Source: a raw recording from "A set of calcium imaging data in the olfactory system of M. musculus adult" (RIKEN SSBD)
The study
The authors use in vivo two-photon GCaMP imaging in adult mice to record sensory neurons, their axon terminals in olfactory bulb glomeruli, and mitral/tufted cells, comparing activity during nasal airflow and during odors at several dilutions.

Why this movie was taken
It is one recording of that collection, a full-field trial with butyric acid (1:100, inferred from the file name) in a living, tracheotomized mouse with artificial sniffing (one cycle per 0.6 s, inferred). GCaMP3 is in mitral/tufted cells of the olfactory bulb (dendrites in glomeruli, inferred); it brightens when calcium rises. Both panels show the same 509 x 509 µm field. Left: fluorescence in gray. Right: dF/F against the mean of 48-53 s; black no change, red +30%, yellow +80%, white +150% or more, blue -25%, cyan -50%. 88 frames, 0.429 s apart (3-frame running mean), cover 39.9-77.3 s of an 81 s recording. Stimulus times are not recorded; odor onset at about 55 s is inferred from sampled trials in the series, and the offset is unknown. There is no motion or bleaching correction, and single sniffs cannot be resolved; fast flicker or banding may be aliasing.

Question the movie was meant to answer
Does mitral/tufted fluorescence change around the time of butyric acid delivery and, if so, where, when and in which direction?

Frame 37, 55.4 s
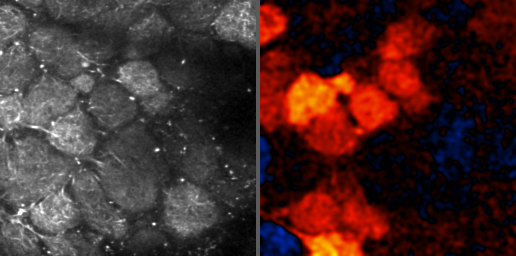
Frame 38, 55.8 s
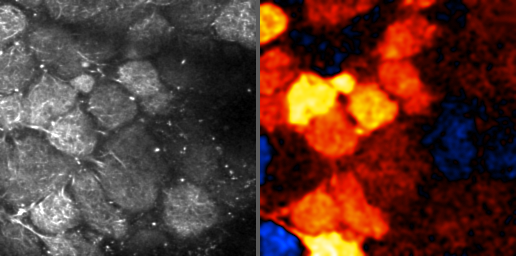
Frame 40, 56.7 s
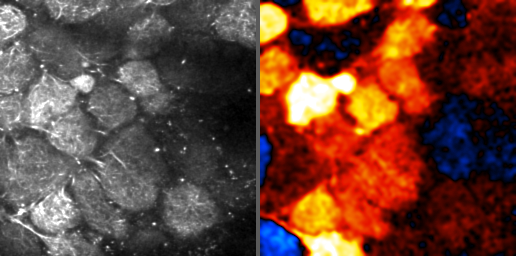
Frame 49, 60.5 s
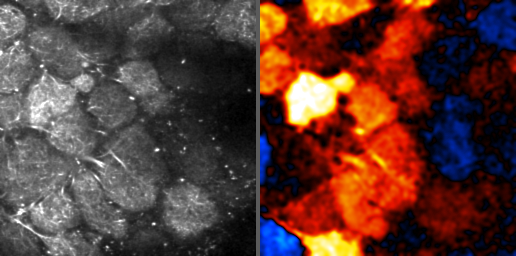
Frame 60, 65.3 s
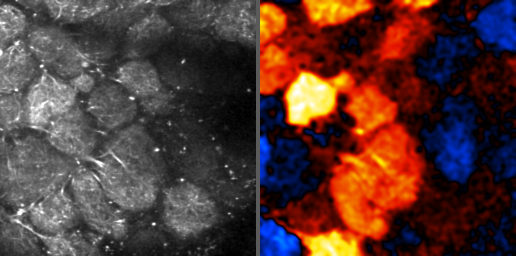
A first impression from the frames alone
Nearly pure OFF channel: little response at odor onset, clear excitation after probable offset. Seen: the strongest glomerulus and several neighbours jump at 55.4-56.7 s, while this glomerulus stays at or slightly below reference and is only weakly raised later. Around 67.8-68.7 s it rises to about +40%, then fades within about 3 s, faster than the other chain members. Residual odor would mainly be expected to extend channels that were already active. Inference: either release from odor-driven inhibition, or return of airflow-driven input that butyric acid had masked. It separates OFF excitation from a tail of the ON response more cleanly than the dim round glomerulus does, because there is almost no ON response to confuse it.

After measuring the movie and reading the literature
Some smell-processing units fire when odor ends
In three of three repeats from one imaged field in a mouse brain, five of five measured regions in a row of smell-processing units brightened just as the response to butyric acid switched off, but only two of the five had stayed nearly silent during the odor, and the unit singled out by the first reader was not one of them.

The tests that would settle the mechanism could not be run: no blank trials, odor-duration series, sensory-terminal imaging, inhibition block or stimulus log came with these files. What follows concerns one field, one odor and three trials.

The reader's 'nearly pure OFF' label does not hold for the glomerulus it named. In 3 of 3 movies that glomerulus ignores odor onset, then climbs to a 14-16% plateau, a third of its later peak. Subtracting a surrounding ring removes the plateau and makes it slightly negative. Because the ring contains the strongest glomerulus, it is undecided whether the plateau is real excitation, neighbour light, or neighbour light hiding suppression.

The OFF rise itself is secure. It reaches +39.9, +39.1 and +40.7% at 68.7 s, about 7-10 times the largest change at pseudo-offsets before odor, and survives ring subtraction. It comes within one frame of the collapse of the strongest response and decays fastest in the chain in 3 of 3. Five of five chain regions rise beyond the null in every movie; only two of five, B and the corner unit, have an ON plateau below 5%. The corner unit survives ring subtraction; B does not stand out from its ring. Files are distinct, shift is at most 0.4 pixel, and puncta are nearly stable at offset, although the OFF increment resembles baseline texture only weakly (0.35-0.37). The 3-frame mean blurs timing but cannot create the step.

Masked airflow drive is disfavoured: the named unit and B do not drop below the airflow baseline, the return overshoots, and the sniff-alias signal in the named unit barely changes. One contrary measurement exists: in a dark region at right the alias shrinks three- to fivefold during odor and returns, without a large OFF response. The alias was detected before, during and after odor, so artificial sniffing appears to continue through offset.

Release from inhibition or rebound in the bulb remains the best guess (about 50%), and is inferred. Against it, no clear suppression precedes the rise in the named unit or B, and a dim region that is suppressed by 8-9% returns only to about baseline. Sensory-neuron OFF input (about 22%) and falling concentration (about 10%) stay open.

PMC13066794 already reports separate, anticorrelated ON and OFF glomeruli in the same dendrites of awake mice; PMC3578271 reports OFF and rebound in juxtaglomerular neurons. What is left is a new case under artificial sniffing, where sniff bursts, the confound named in PMC3610170, are unlikely. Whether the source paper plots it is unknown.

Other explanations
1) Airflow drive masked by butyric acid and returning: about 10%. Against: 2 of the 5 regions (named, B) do not fall below the airflow baseline, and restored input should not overshoot by 35-40%. Sniff-alias amplitude in the named unit is 0.070-0.085 before, 0.066-0.069 during and 0.073-0.078 after odor; B rises from 0.010-0.017 to 0.036-0.049 (equally corrected control frequencies 0.005-0.016). For: in a dark region at right it falls from 0.051-0.060 to 0.010-0.022 during odor and returns to 0.038-0.045, as masking would predict, though without a large OFF overshoot (peak 2-3%). Amplitudes are corrected about 5-fold for filtering and may include neighbour light. The needed test, stopping airflow at offset, was not available.
2) OFF input from sensory neurons: about 22%. Untested; needs axon-terminal imaging. PMC8059884 finds suppression of mitral/tufted calcium nearly always matched in glutamate input.
3) Transient excitation as concentration falls: about 10%. Fits the fast named unit better than the slow B and corner. Needs the dilution series.
4) Valve transient or a contaminant in the flush line: about 5%. No matching onset transient in the named unit, B or corner; no blank trial.
5) Focus, motion or neighbour light as the whole cause: about 3%. The strongest neighbour is falling, puncta are stable, and the named unit and corner survive ring subtraction; B does not.

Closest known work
NEAREST: PMC13066794 (opened). Two-photon imaging of mitral/tufted dendrites in glomeruli of awake Thy1-GCaMP6f mice: distinct populations respond at onset and offset, anticorrelated, with release from inhibition suggested. Same: cell class, compartment, separate ON and OFF glomeruli, proposed mechanism. Differs: awake and freely sniffing, 5 s odor, other odors. Left as new: one field under artificial sniffing, and a fast unit beside slower ones.
PMC3578271 (opened): OFF responses followed odor duration in juxtaglomerular neurons, and rebound in 4 of 7 inhibited ones. Differs: cell type.
PMC6397952 (passages): single mitral/tufted cells respond to concentration decrements.
PMC8059884 (passages): glutamate and calcium match, including suppression; bears on rival 2.
PMC3610170 (passages): apparent offset responses from sniff bursts in awake mice.
PMC7335155 (passages): sensory-neuron antagonism in mixtures, not offset.

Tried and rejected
Duplicate files, lateral motion: rejected. Focus change: unlikely, not fully excluded. Chance: rejected by the pseudo-offset null. Spill-over from the strongest glomerulus as the OFF source: rejected, it is falling; as the source of the later plateau: open. B as a separately resolved OFF unit: not shown by ring subtraction. My earlier wording 'the three strongest OFF areas' is withdrawn: the a check mask gives two large regions along the top (2,229 and 3,106 px) and one of 105 px. Timing agreement below one frame is not claimed. Raw-data effect: a 3-frame mean and blur can smear times by about 0.43 s and mix neighbours, but cannot create a step about 7-10 times the null; single-plane axial mixing cannot be removed. Not runnable: blanks, dilutions, terminals, duration, GABA block, logged stimulus.

